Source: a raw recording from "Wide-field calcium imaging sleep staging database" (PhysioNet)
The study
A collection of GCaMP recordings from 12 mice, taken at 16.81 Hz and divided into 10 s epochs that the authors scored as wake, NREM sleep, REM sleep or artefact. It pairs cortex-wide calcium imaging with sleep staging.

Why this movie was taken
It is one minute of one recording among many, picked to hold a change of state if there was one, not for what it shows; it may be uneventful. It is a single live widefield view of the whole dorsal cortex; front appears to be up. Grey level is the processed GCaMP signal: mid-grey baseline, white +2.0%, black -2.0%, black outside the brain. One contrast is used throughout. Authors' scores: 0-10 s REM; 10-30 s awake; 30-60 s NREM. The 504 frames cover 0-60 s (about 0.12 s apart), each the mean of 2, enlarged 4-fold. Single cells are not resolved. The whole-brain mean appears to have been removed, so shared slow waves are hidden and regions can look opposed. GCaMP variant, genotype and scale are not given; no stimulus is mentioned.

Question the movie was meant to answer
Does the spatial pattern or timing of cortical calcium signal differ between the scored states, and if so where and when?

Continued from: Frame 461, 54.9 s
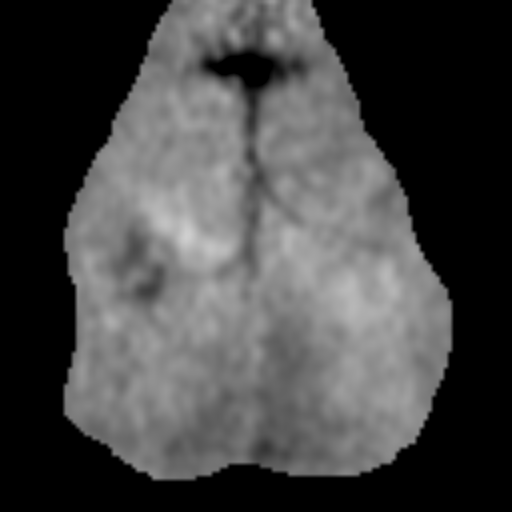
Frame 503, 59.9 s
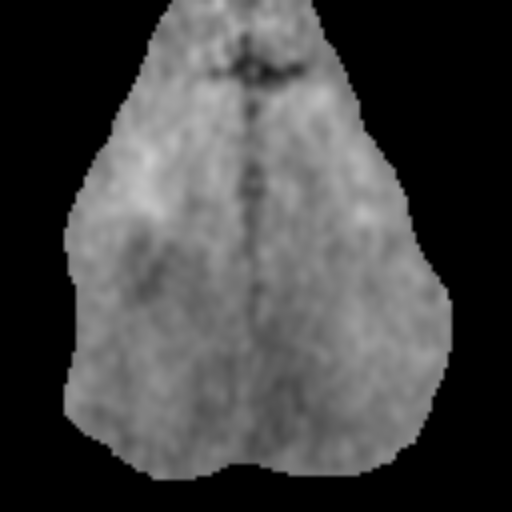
The sleeping cortex stays in a broadly active phase to the end of the minute, but parietal-somatosensory cortex pulses within it. After the band spreads medially, central and parietal cortex rises on both sides, more in the hemisphere that had dipped, at about 55.0, 55.9, 56.5, 57.2 and 58.0-58.2 s, each time reaching 0.65-0.8%. Between pulses it falls back toward or slightly below baseline, while frontolateral cortex is raised in several of the gaps (55.7, 56.2, 57.5 s). The last pulse adds paired medial motor patches at 58.2 s, and activity then settles frontolaterally by 59.0-59.9 s.

Pulses 0.6-0.9 s apart, in step across the hemispheres, suit delta-range NREM up-states like those of the first NREM seconds. This back-to-front ending again argues against a fixed wave direction.

Retrosplenial and medial visual cortex stays low, easing at the end. The sinus is dark throughout but weakening, consistent with a sustained calcium rise exposed by mean removal, or slower blood change.

No deep parietal dip is seen for five seconds, so my 3-5 s rhythm was not regular. Prolonged NREM activation or a brief arousal could explain this.

Across this minute, sustained posterior medial excess marks REM and fades only several seconds into scored wake. Wake and NREM share many maps, and differ more clearly in the fast pulsing; one transition cannot establish a rule.

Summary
Local cortical populations raise calcium when they fire, and GCaMP reports this, pooled and slowed. Thalamic and callosal connections couple the hemispheres, while neuromodulators set the state. With the whole-brain mean removed, only relative regional activity is visible.

In scored REM, posterior medial cortex, probably retrosplenial and visual, stayed about 1% above baseline on both sides while frontal-motor cortex stayed low (0-8 s). The pattern weakened around the scored awakening (8.9-10.3 s), returned almost intact at 10.5 s, and faded only by about 15.5 s. The waking cortex then shifted, slowly, between somatosensory-parietal activations (13.5, 17.2, 22.0 s), a frontal deficit (18.1-19.1 s), medial low strips (20.0, 23.3-24.8 s) and frontal activations (20.4-21.1, 25.8-27.3 s).

Scored NREM began with somatosensory-parietal pulses 0.6-1.2 s apart, in step across the hemispheres and alternating with frontal bursts (30.0-39.4 s). These weakened while one hemisphere's parietal cortex dipped every 3-5 s (41.7, 45, 48, 52.4-53.3 s), then returned in a broadly active phase (55-58 s). Alternating NREM up- and down-states could produce both rhythms. Large veins swung between bright and dark over a few seconds, reversing in about one second at the fastest.

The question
Partly. REM has the clearest map: its posterior medial excess was sustained for eight seconds, and the later sustained waking and NREM frontal maps had low retrosplenial cortex (26.6, 36.1 s). This fits other mouse imaging, with retrosplenial cortex most active in REM and motor cortex suppressed (PMC9653484). The map does not obey the epoch boundary, however: it reappeared at 10.5 s in scored wake. In another recording of this mouse it also lasted about six seconds into scored wake, and in a third a weaker version was present during NREM before REM. It is therefore not exclusive to REM.

Wake and NREM share maps but differ in timing here. Fluctuations faster than about 2 s in one hemisphere's somatosensory-parietal cortex were roughly twice as large at 30-40 and 50-60 s as in wake before 28 s, beginning near 29 s; at 40-50 s they were only slightly larger. In the third recording NREM showed them too, but so did the first 10 s of REM, and two other mice showed no clear difference. In another study, calcium oscillations in this band did not follow EEG delta (PMC9653484). One bout of each state, mean removal and vascular residue prevent a general rule.

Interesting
1. The same hemisphere's parietal cortex dips about twice as deeply (1-1.2% against 0.5%) and pulses about twice as strongly as the other, and the stronger pulsing recurs on that side in another recording of this mouse. A stable bias, neural or from preparation or haemoglobin correction, is therefore likelier than one night's local sleep. Recurrence: confident; cause: low confidence. Bilateral electrodes in several mice would test it.

2. The sinus and frontal veins mirror somatosensory-parietal activity with little delay, about 0.1-0.2 s or less. Haemodynamics driven by that activity should lag more. Mean removal may expose hidden global calcium changes, but opposite vessel signals (29.6, 45.6 s) imply blood or motion too. Moderate confidence. Compare data before mean removal with reflectance channels and movement records.

3. The first one-sided parietal dip (28.9 s) and the fast pulsing begin just before scored sleep, so local NREM-like activity may precede the scored onset; drowsy waking and 10 s scoring fit too. Low confidence. Align many transitions with EEG, EMG and pupil size, scored in shorter epochs.

